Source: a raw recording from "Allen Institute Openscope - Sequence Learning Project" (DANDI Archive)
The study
Head-fixed mice on a running wheel passively watch three 2 s greyscale natural movie clips (A, B, C) while a multi-plane two-photon microscope images four visual cortical areas at two depths each. Random-order sessions come before and after training sessions in the fixed order A-B-C. The study asks whether neurons come to predict a learned sequence, and whether this is common to several areas.

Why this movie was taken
It is one excerpt of many recordings, not chosen for what it shows. Awake female mouse 688426 (148 days; Cux2-CreERT2;Camk2a-tTA;Ai93), 45 min into a training session, repeats 451-461 of 500, with two earlier training sessions on record. Lateromedial visual cortex (LM), one plane 267 µm deep. GCaMP6f in upper-layer excitatory neurons brightens when a cell fires. Left: fluorescence, fixed contrast. Right: dF/F against each pixel's median in this clip, 0% black to +86% white; flickering speckle is noise. 142 frames over 59.32 s (about 0.42 s apart, 4 raw frames averaged); 1.2 µm per pixel. Clips run back to back: C at 0.8 s, A 2.8, B 4.8, and so on. Mean running speed is 0-2 cm/s except 28 at 45-48 s and 15 at 48-51 s. Border cropped, shrunk, smoothed; steady activity is hidden in dF/F.

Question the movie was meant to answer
Which cells change in brightness, when, and is there any relation to the clips or to running?

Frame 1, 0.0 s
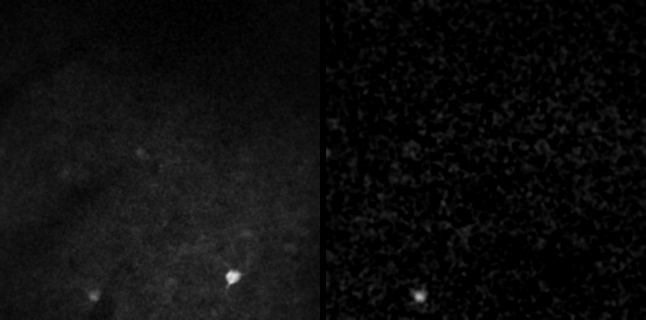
This is upper-layer circuitry in LM, a higher visual area that receives much of its input from primary visual cortex. Its excitatory neurons fire when their combined visual, recurrent and feedback drive crosses threshold. Each spike lets calcium in through voltage-gated channels; GCaMP6f binds it and brightens within tens to hundreds of milliseconds, then fades over roughly a second as calcium is cleared. At about 0.42 s per frame, the movie follows bursts, not single spikes. With A-B-C repeating every 6 s, a clip-driven cell should recur at a fixed phase; a cell driven by running or arousal should instead follow the bout at 45-51 s. Fixed order alone cannot separate prediction from plain clip tuning.

The mouse is nearly still and clip B is playing. The network looks sparsely active: one soma near the lower edge stands above its own median, so it is probably firing or still clearing calcium from a burst just before the excerpt. The brightest neuron, with a short process leaving its soma, is absent from dF/F, so it sits near its usual level; that could mean sustained activity, strong indicator expression or poor health. Most other neurons merge into the dim neuropil, and the dark bands are probably blood-vessel shadows.

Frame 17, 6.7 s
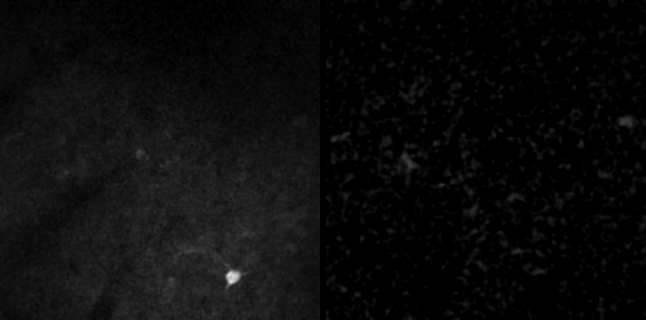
Small, changing groups of LM neurons fire briefly as the clips pass, while the animal stays nearly still. The soma near the lower edge falls almost to baseline by 1.3 s, so its calcium is cleared about as fast as GCaMP6f allows. One cell on the left is active late in clip C (2.1 s), then a few cells just after A begins (2.9 s), one of them near the lower edge with short processes. Late in A (4.6 s) three scattered cells are up together at similar strength. Most have faded by 5.5 s, in B.

This fits different neurons responding to different moments of the movie, but one cycle cannot separate that from spontaneous firing. The lower-edge soma is not clearly active again at 5.5 or 6.7 s, around one cycle later, which weakens a reliable clip-B response; a brief one could fall between.

An arching process that seems to leave the brightest neuron brightens by roughly 15% at 2.5-2.9 s and again at 5.9 s, and is back at its usual level by 6.7 s, without any rise in that soma. Local dendritic calcium is possible, but its far end approaches the lower-edge cell active at 2.9 s, so it may be that cell's dendrite instead.

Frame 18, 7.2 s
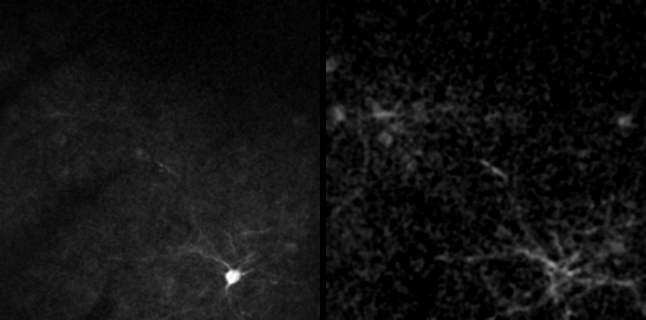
The brightest neuron has probably fired a burst about 0.4 s into clip C. Its dendrites rise together in dF/F on all sides, and its soma brightens modestly. In cortical pyramidal cells, spikes travel back into the dendrites and open voltage-gated calcium channels, which would load much of the arbor within one frame. The weaker dF/F at the soma fits high resting fluorescence, which shrinks any fractional change, or partly saturated indicator. A detached bright segment farther out may be a dendrite of the same cell dipping through the plane, as a faint line leads toward it.

The arching process that had brightened alone at 5.9 s now rises with the rest of the arbor, so at least part of it probably belongs to this cell. A focus shift cannot be excluded, because other small structures also appear and vanish.

Somata and neuropil on the left rise too, while the right-edge cell was already up before C. No comparable arbor-wide rise was noted at 1.3 s, the same phase one cycle earlier, so a reliable response to clip C is unproven.

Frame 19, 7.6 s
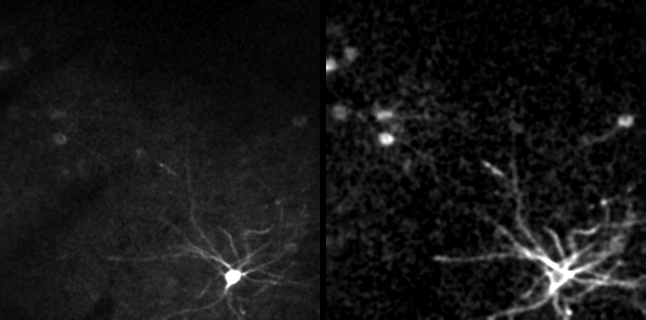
The brightest neuron is still firing, 0.8 s into clip C. GCaMP6f reaches its peak within about a tenth of a second of a single spike, so a rise that keeps growing into a second frame points to a train of spikes adding calcium faster than pumps clear it. Its proximal dendrites now approach or reach the top of the dF/F scale, and thinner, distal branches have become visible along their length. The soma's center lags its rim, probably through nuclear exclusion or saturation.

Because the same branches intensify in place while separate somata also rise, a focus shift is now an unlikely main cause. Two cells on the left strengthen, two more appear near the upper left edge, and the right-edge cell brightens along with its own process. Shared drive from the clip is plausible, but a spontaneous network event would look similar.

The detached segment lies beside a newly visible long dendrite, so the earlier link to this neuron remains unproven.

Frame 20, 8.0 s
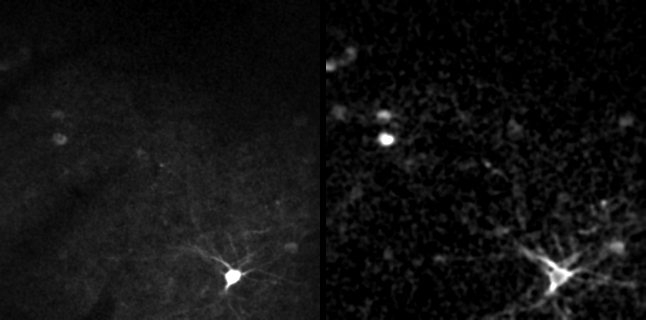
The brightest neuron's burst has probably ended or slowed sharply by 1.2 s into clip C, and its arbor is clearing calcium from the tips inward. Thin distal branches, including the long dendrite, lose most of their dF/F within one frame, while the soma rim and thick proximal dendrites stay high. Thin dendrites have more membrane per volume, so pumps generally empty them faster; weaker signal there also reaches the noise sooner. The soma's center is still grayer than its rim, so nuclear exclusion or saturation now fits better than the lag I described.

The other cells do not follow one time course. The right-edge cell and its process fade, the lower cell of the left pair stays strong or rises slightly, and a soma beside the bright neuron emerges from a diffuse patch. This staggering weakens a single synchronous network event and fits neurons driven by different moments of the clip, though one pass cannot show it. The detached segment fades too, but so does the right-edge cell, so shared timing does not prove its origin.

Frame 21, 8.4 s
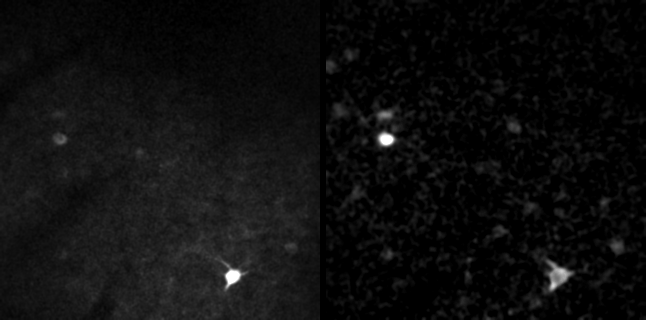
The brightest neuron keeps losing its excess dF/F, now 1.6 s into clip C, and what remains is the soma with short dendritic stubs. If this is calcium recovery, the large-volume compartments are the last to empty, which extends the tip-inward order seen at 8.0 s and gives no sign of new firing. The soma's center and rim are also closer in brightness than before.

The loss is strikingly abrupt, however. Nearly all fine processes vanish within one frame, including the detached segment and small spots far from this cell. A slight axial return of the tissue would do the same, so my 7.6 s judgment that a focus shift was unlikely was too firm.

The lower cell of the left pair stays at the top of the scale with its cytoplasmic ring still clear, so it is probably still firing or clearing a large load. Its upper partner, the upper-left cells and the bright neuron's neighbour fade, so activity narrows to fewer cells late in clip C.

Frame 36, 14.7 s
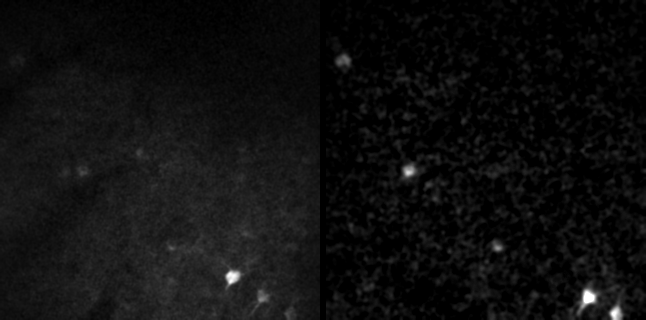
LM passes through a lull in clip B and then recruits a largely different set of neurons in clip C, while the mouse stays nearly still. The left pair's lower cell clears its calcium by 11.8 s. The brightest neuron's soma does not fade smoothly: it falls to about 28% dF/F at 9.7 s and rebounds to about 45% at 10.1 s, late in A, with only short dendritic stubs. A few added spikes are likelier than slow clearance, which weakens my 8.4 s reading of simple recovery. In the same frame the lower-left soma first seen at 0.0 s brightens as a ring, with small dendrite-like segments near it.

At 13.0 s, just 0.2 s into C, a soma near the lower edge fires strongly and briefly, and a neighbour above it starts. By 13.5 s the brightest soma rises only faintly, where one cycle earlier its arbor was near the top of the scale. That is at most a weak, unreliable clip response, gone by 14.7 s.

Another cell, beyond it toward the lower edge, strengthens from a faint rise at 11.8 s to strong firing as C ends, so its activity spans a clip boundary. A bottom-edge cell joins it, and a soma near the silent left pair brightens. Such variability fits state-dependent or recurrent drive adding to the visual input.

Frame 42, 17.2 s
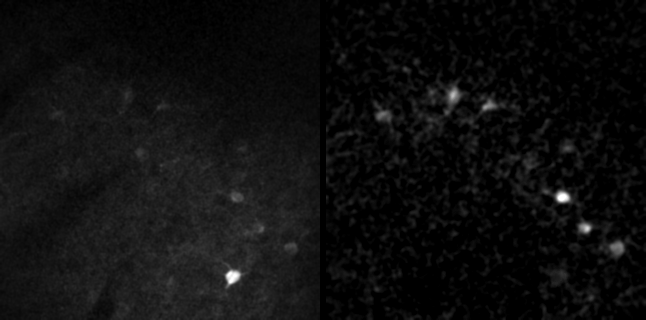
LM falls almost silent during clip A, then recruits a partly new group of neurons around the A-to-B transition. The cells active as C ended mostly clear within about 0.8 s, but the strong cell near the lower edge takes until about 16.4 s to become faint. This suggests a larger calcium load, or some spikes continuing into A.

At 16.8 s, as B starts, two somata beyond the brightest neuron and one far across the field begin to rise, with a diffuse haze of neuropil around the upper group. By 17.2 s the first of these is near the top of the scale, a third cell completes a short row, and two more upper cells appear. Two are not new: the row's third cell is the brightest neuron's neighbour, and one upper cell belongs to the left pair. Both fired near 8 s, in C. The same neurons therefore join different groups at different moments. The brightest neuron shows no comparable burst.

The mouse is nearly still, so running does not explain this recruitment. Shared input at the clip change is plausible, and the phase is close to the scattered activity at 4.6 s. However, the lull noted one cycle earlier argues against a dependable response, and rises seen already at 16.8 s could have begun late in A.

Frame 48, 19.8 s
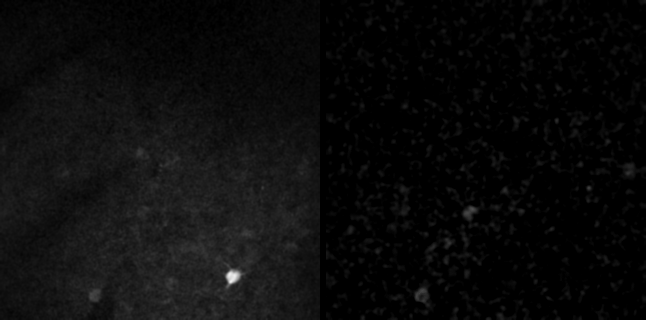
LM's recruitment at the A-to-B transition ends as a brief volley, and the network is nearly silent before clip C begins. The first cell of the row drops from near the top of the scale to about half in one frame and is almost gone by 18.1 s, as expected when a short burst stops and calcium is pumped out. The row's outermost cell and one upper cell with a process peak a frame later, at 17.7 s, so firing was staggered, or some cells fired longer. The neuropil haze fades first, which suggests that the shared input had already waned.

Late in B, the lower-left soma that was active at 0.0 and 10.1 s rises weakly again. It remains faint, dips at 19.4 s and returns as a ring at 19.8 s, so low-rate firing across the clip boundary is plausible. A mid-field soma joins it 1 s into C. The brightest neuron shows no burst, a third near-still pass of this phase without one, further weakening clip C as a sufficient trigger.

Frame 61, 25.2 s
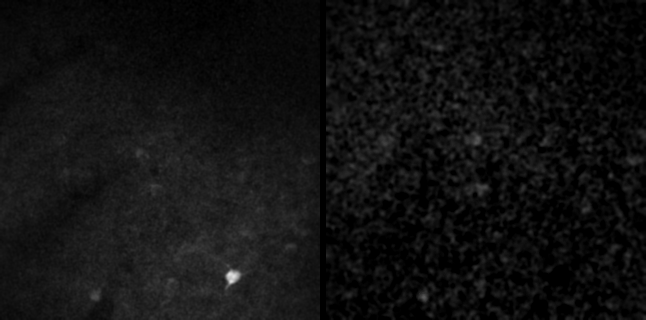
The weakly active lower-left soma fires strongly late in clip C and again in A, while the mouse remains nearly still. It jumps to saturation in dF/F at 20.2 s, and its unsaturated fluorescence shows a second, higher jump at 21.9 s. It then falls by half in about 1.5 s and is faint by 25.2 s. Two bursts, each followed by calcium clearance, explain this better than continuous spiking through B, and they fall at different clip moments. At both jumps a chain of four short segments lights up nearby; three of the sites also lit with its weak rise at 10.1 s. They fade long before the soma, as thin dendrites should, so they are probably its dendrites crossing the plane.

Other activity is brief. A dendrite-like segment in the upper left appears at 20.6 s and its soma at the far end a frame later. A neighbour of the earlier mid-field cell fires in A, and a cell beside the lower-left soma in B. The A-to-B volley does not recur, further weakening it as a dependable response.

At 25.2 s, the brightest neuron lacks the arbor-wide rise it had at this phase of C at 7.2 s. A diffuse rise across the upper field could be neuropil activity or slight tissue motion.

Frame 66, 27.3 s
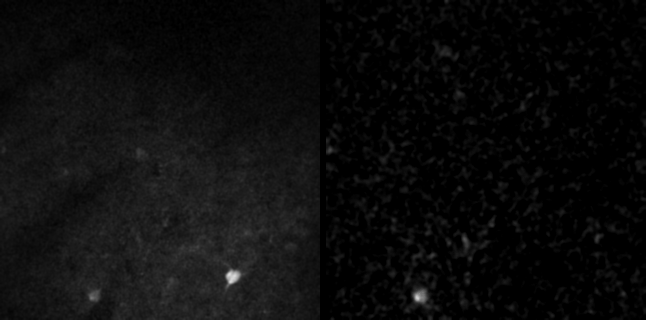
LM stays nearly silent through the rest of clip C, then the lower-left soma fires abruptly just after clip A begins. The weak mid-field cells lose their signal by 25.7 s, together with the diffuse haze, so slight tissue motion may have contributed to both. A soma near the brightest neuron rises weakly at 25.7 and 26.1 s and is gone by 26.5 s, probably after only a few spikes.

The lower-left soma falls to baseline by about 26.1 s, so its long episode has truly ended. It is still quiet at 26.9 s, yet at about half the dF/F scale at 27.3 s, 0.5 s into A, which points to a fresh burst. One of the dendrite-like segments that lit with its bursts at 20.2 and 21.9 s appears again at the same place, so it is probably this cell's dendrite, although no link is visible.

The cell also rose in A at 10.1 and 21.9 s, which suggests clip drive. However, those rises came more than a second into the clip, and it stayed quiet in A at 3-5 s and 15-17 s, so raised excitability remains plausible. The mouse is nearly still.

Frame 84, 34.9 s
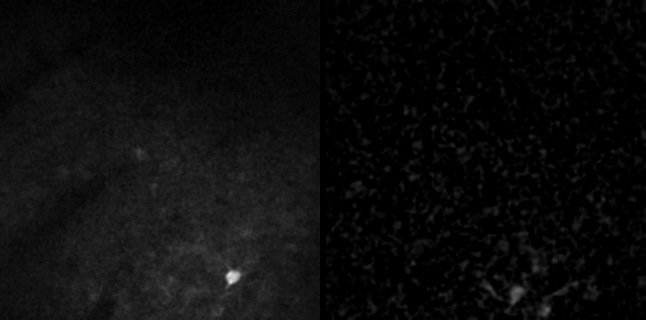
LM runs through nearly a full cycle with little visible activity beyond the lower-left soma, then recruits a small local group near the brightest neuron around the A-to-B change. The lower-left soma jumps a second time at 28.2 s, 1.4 s into A, reaching saturation, and its dendrite-like segments light up with it. It then falls by half in little more than a second and clears by about 31 s, so this episode is two bursts in A and a clearance in B. The soma stays silent through the next A, which weakens clip A as a sufficient trigger.

A bottom-edge cell fires first in the new group, near the top of the scale at 34.5 s, late in A, with local haze and dendrite-like processes. By 34.9 s, as B starts, it has dropped to about a quarter of that, while a soma between the two main neurons, faintly up at 33.7 s, reaches about 28%. The firing is therefore staggered and begins before the clip change. The brightest soma does not rise, and running remains minimal. A different group was active at this change at 16.8 s, fitting variable recurrent drive.

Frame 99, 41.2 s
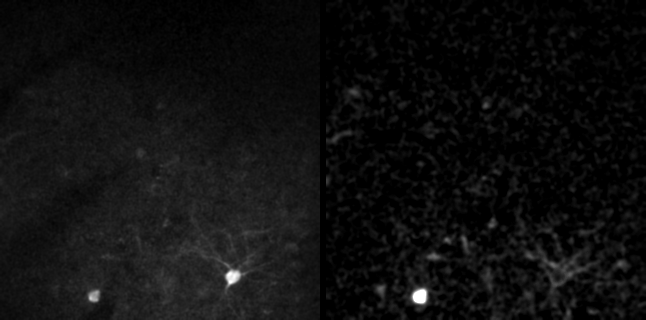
LM moves from near-silence at the start of clip C into a broader episode of firing across C, A and B, while the mouse is still nearly motionless. The group near the brightest neuron has cleared by 36.2 s. The lower-left soma starts as a ring at 37.4 s, 0.5 s into C, peaks at 37.9 s and clears through A with a small bump at 40.0 s. It bursts again at 41.2 s, 0.3 s into B. Its bursts have now begun in C, A and B without a shared phase, which argues for fluctuating excitability over clip drive.

The four dendrite-like segments reappear at 37.4 s, when the brightest neuron's arbor is silent, and again at 41.2 s. They therefore belong most probably to the lower-left soma.

A lower-right cell, the cell beside the lower-left soma and one upper-left cell are already firing at 38.7 s, just before A. More upper-left cells join at 39.1 s, one with the long process seen at 20.6 s; most are weaker by 40.4 s.

At 41.2 s, the brightest neuron's arbor rises again, 0.4 s into B rather than C, which weakens clip C tuning further.

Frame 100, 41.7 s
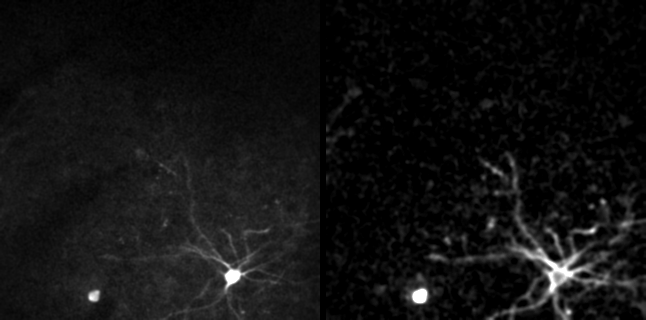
The brightest neuron is firing a second strong burst, about 0.9 s into clip B, and calcium is now raised through nearly every branch in the plane. The proximal dendrites climb from faint to the top of the dF/F scale in one frame, and thin branches fill about 150 µm from the soma. Such a rise fits a spike train propagating back into the dendrites, with local dendritic spikes possibly adding calcium. The soma's center again stays below its rim, as in the first burst.

That burst came early in C, so neither clip alone explains this cell's firing. The mouse is nearly still, so current running does not either. The lower-left soma is also still firing: it is saturated in dF/F, but its unsaturated fluorescence keeps climbing, so two cells burst in overlapping time.

The end of one long branch now reaches the nearest of the segments I gave to the lower-left soma. That site lit at 20.2, 28.2 and 37.4 s without this arbor, so two dendrites probably meet or overlap there. The beaded segment beside the long dendrite remains unjoined.

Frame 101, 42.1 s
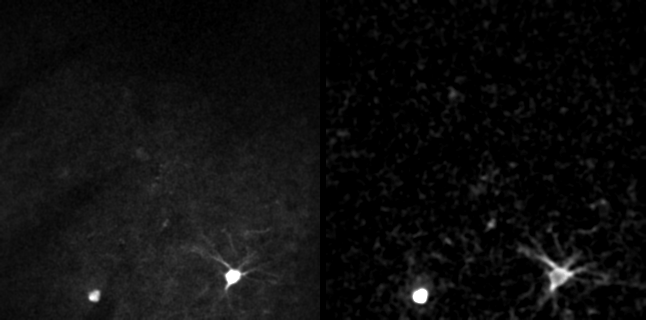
The brightest neuron has probably stopped firing or slowed sharply by 1.3 s into clip B, and its arbor is clearing calcium from the tips inward, as after its first burst. The long branches lose nearly all their dF/F within one frame, while the thick proximal dendrites fall only to an intermediate level. The soma is slowest: its center changes little as its rim dims, so the two approach each other.

The lower-left soma stays saturated and a small spot near the vanished long dendrite holds its brightness, so activity has not simply dropped everywhere. That spot is probably not part of this arbor. Its persistence also weakens the tissue-shift alternative I raised at 8.4 s, although a shift of a few micrometres could still hide some thin branches.

The beaded segment disappears with the arbor, as the detached segment did in the first burst. This shared timing makes membership in the same cell more plausible, but no connection is visible.

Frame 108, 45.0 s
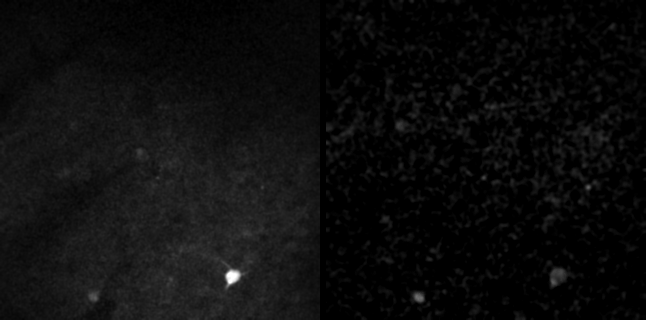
LM quiets from late clip B through C, so the running bout begins with few neurons clearly active. The brightest neuron clears its remaining dendritic calcium by 42.9 s, while its soma fades to a low level and stays there from 43.8 to 45.0 s. A similar slow tail followed its first burst, so it may reflect strong calcium buffering in a heavily expressing cell more than continued firing, though sparse spikes remain possible. No new arbor-wide burst appears 1 s into C, further weakening C as its trigger.

The lower-left soma stays saturated in dF/F into C, but its unsaturated fluorescence peaks at 42.1 s and has fallen by about half by 43.8 s, so it probably stopped or slowed in B and was only clearing calcium during C. A few other cells flicker briefly: an upper-left pair as C starts and a right-edge soma mid-clip.

The small spot that outlasted the bright arbor at 42.1 s fades over the next second. It had lit with earlier bursts of the lower-left soma, so it is probably that cell's dendrite. At 45.0 s, a faint diffuse rise could be neuropil or tissue motion, and no clear running response is visible yet.

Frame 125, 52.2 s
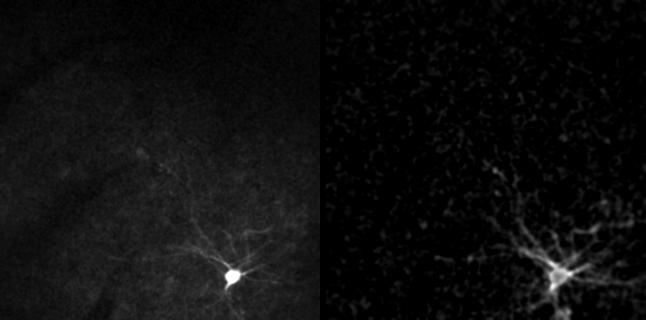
The start of the running bout coincides with a group event in LM, but activity then returns to scattered firing, and the brightest neuron bursts as the bout ends. At 45.4 s, 0.5 s into A, about seven upper and right-hand somata rise together in a neuropil haze; the strongest, with a process, takes until about 47 s to fade. Others toward the upper left then fire mostly in turn, and the cell with the long process stays up from 48.0 s to about 50 s. In other work, the sign of running effects varies across higher visual areas (PMC8967903). Here no lasting plane-wide rise appears, groups as large formed while the mouse was still, and one bout cannot separate running from chance or the clip change. The lower-left soma falls silent. The brightest soma's tail is gone by 47.5 s, with a weak rise at 48.4 s.

That soma rises again to about 20% from 51.3 s, and at 52.2 s, 1.4 s into A, its arbor has filled, probably by a back-propagating spike train. Its three bursts now fall in C, B and A, so single-clip tuning is unlikely; recurrent drive or arousal after running is possible. The beaded segment rises with it again, supporting a shared cell.

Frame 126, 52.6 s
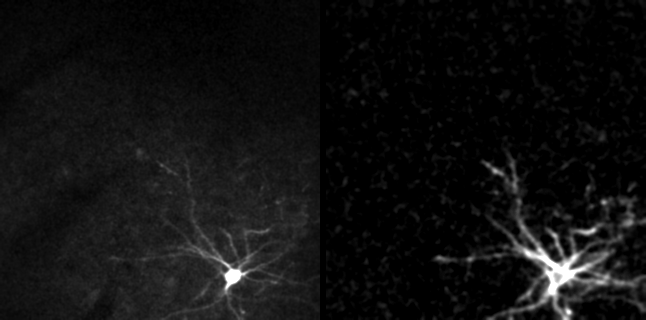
The brightest neuron is still firing 1.8 s into clip A. Calcium climbs for a second frame, as in its two earlier bursts, so a train of spikes is likelier than one spike. The proximal dendrites reach the top of the dF/F scale, and thin branches that were faint and broken become continuous to their far ends. My description of the whole arbor as already filled at 52.2 s was therefore premature. Back-propagating spikes probably load these branches, perhaps helped by local dendritic spikes. The soma's center again stays below its rim.

The beaded segment now nearly meets the long dendrite through a faint bridge, so it is probably a side branch of this cell.

No other soma clearly rises and the surrounding neuropil stays dark, so a broad network event is unlikely in this plane. Selective input or this cell's own excitability fits better. The mouse is nearly still again, though lingering arousal after the run could contribute.

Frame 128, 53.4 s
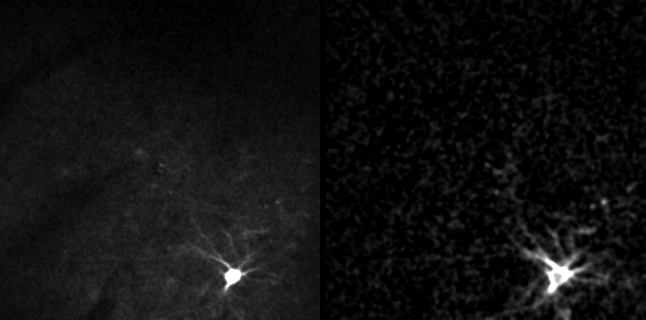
The brightest neuron has probably stopped firing or slowed sharply around the A-to-B change, and its dendrites are clearing calcium from the tips inward, as after its two earlier bursts. This time the loss is spread over two frames. At 53.0 s the long branches are dimmer but can still be followed to near their ends; by 53.4 s, 0.6 s into B, they are broken or gone, while the soma rim and thickest dendritic stubs stay near the top of the scale. Such graded fading without a change in outline fits calcium extrusion better than a focus shift. The slower loss could mean that a few more spikes followed the peak.

The beaded segment fades with the long dendrite, again supporting a shared cell. Two small spots near the right-hand branches outlast their surroundings, so they may belong to another neuron or be slow-clearing dendritic swellings.

No other soma clearly rises, so this clip change recruits no visible group here.

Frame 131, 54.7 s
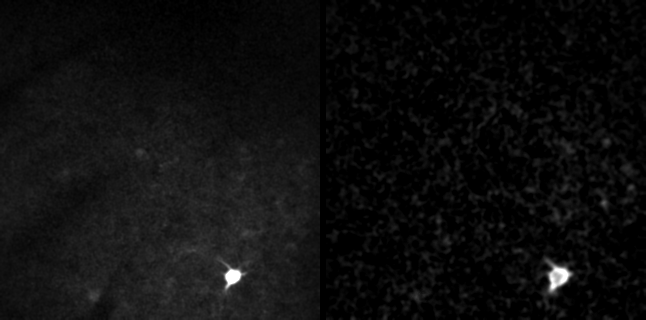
The brightest neuron moves through late clip B with calcium still high in its soma, while its dendrites finish losing theirs. By 53.9 s the branches have shrunk mainly to the thick proximal ones, and by 54.3 s to short stubs. The somatic rim then stays near the top of the dF/F scale, and the center has held near 65% since 52.6 s. Over the same two seconds after its first two bursts, the center had already fallen by about half. The same cell and indicator now hold longer, so buffering alone is not enough: a larger calcium load that saturates the indicator, or continued spiking, is likely.

The lower-left soma becomes visible again in raw fluorescence from 54.3 s, reaching about a third above its quiet level at 54.7 s, late in B. It barely shows in dF/F because its long episodes raise its own median. It was at its usual quiet level during the burst, so this is probably weak firing, not tissue returning to focus.

One spot near the right-hand branches fades slowly, the other is lost by 53.9 s, and no other soma clearly rises.

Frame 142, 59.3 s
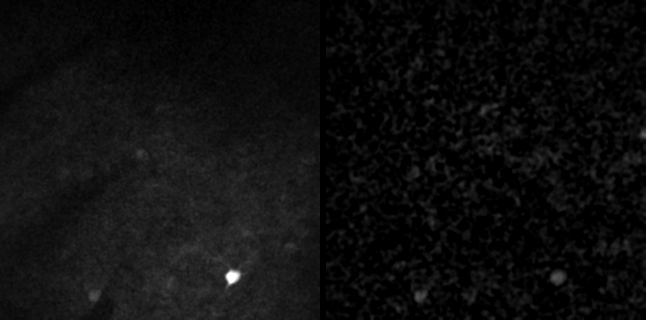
The brightest neuron spends the last 4.6 s clearing calcium from its soma, with no sign of a new burst in C, A or early B. Its stubs are gone by 56.4 s. The soma holds close to its peak until about 55.5 s and then fades steadily to a weak signal at 59.3 s. Its center takes over 6 s to halve from the peak, against about 2 s after each of the first two bursts. Heavy buffering alone should slow all three alike, so a larger load or longer firing probably adds to it. The rim falls faster than the center and ends slightly below it, so some indicator probably fills the nucleus and reports slower calcium there. In other work, nuclear GCaMP accumulates with strong, long expression and goes with abnormal calcium responses (PMC9699699).

Two cells fire in turn during A: at 57.2 s the row's first cell from 17.2 s, nearly gone by 58.5 s, and the lower-left soma, at about half scale at 58.5 s and fading in B. With the mouse nearly still, running does not explain them. Across the excerpt, sparse, variable firing shows no dependable clip locking.

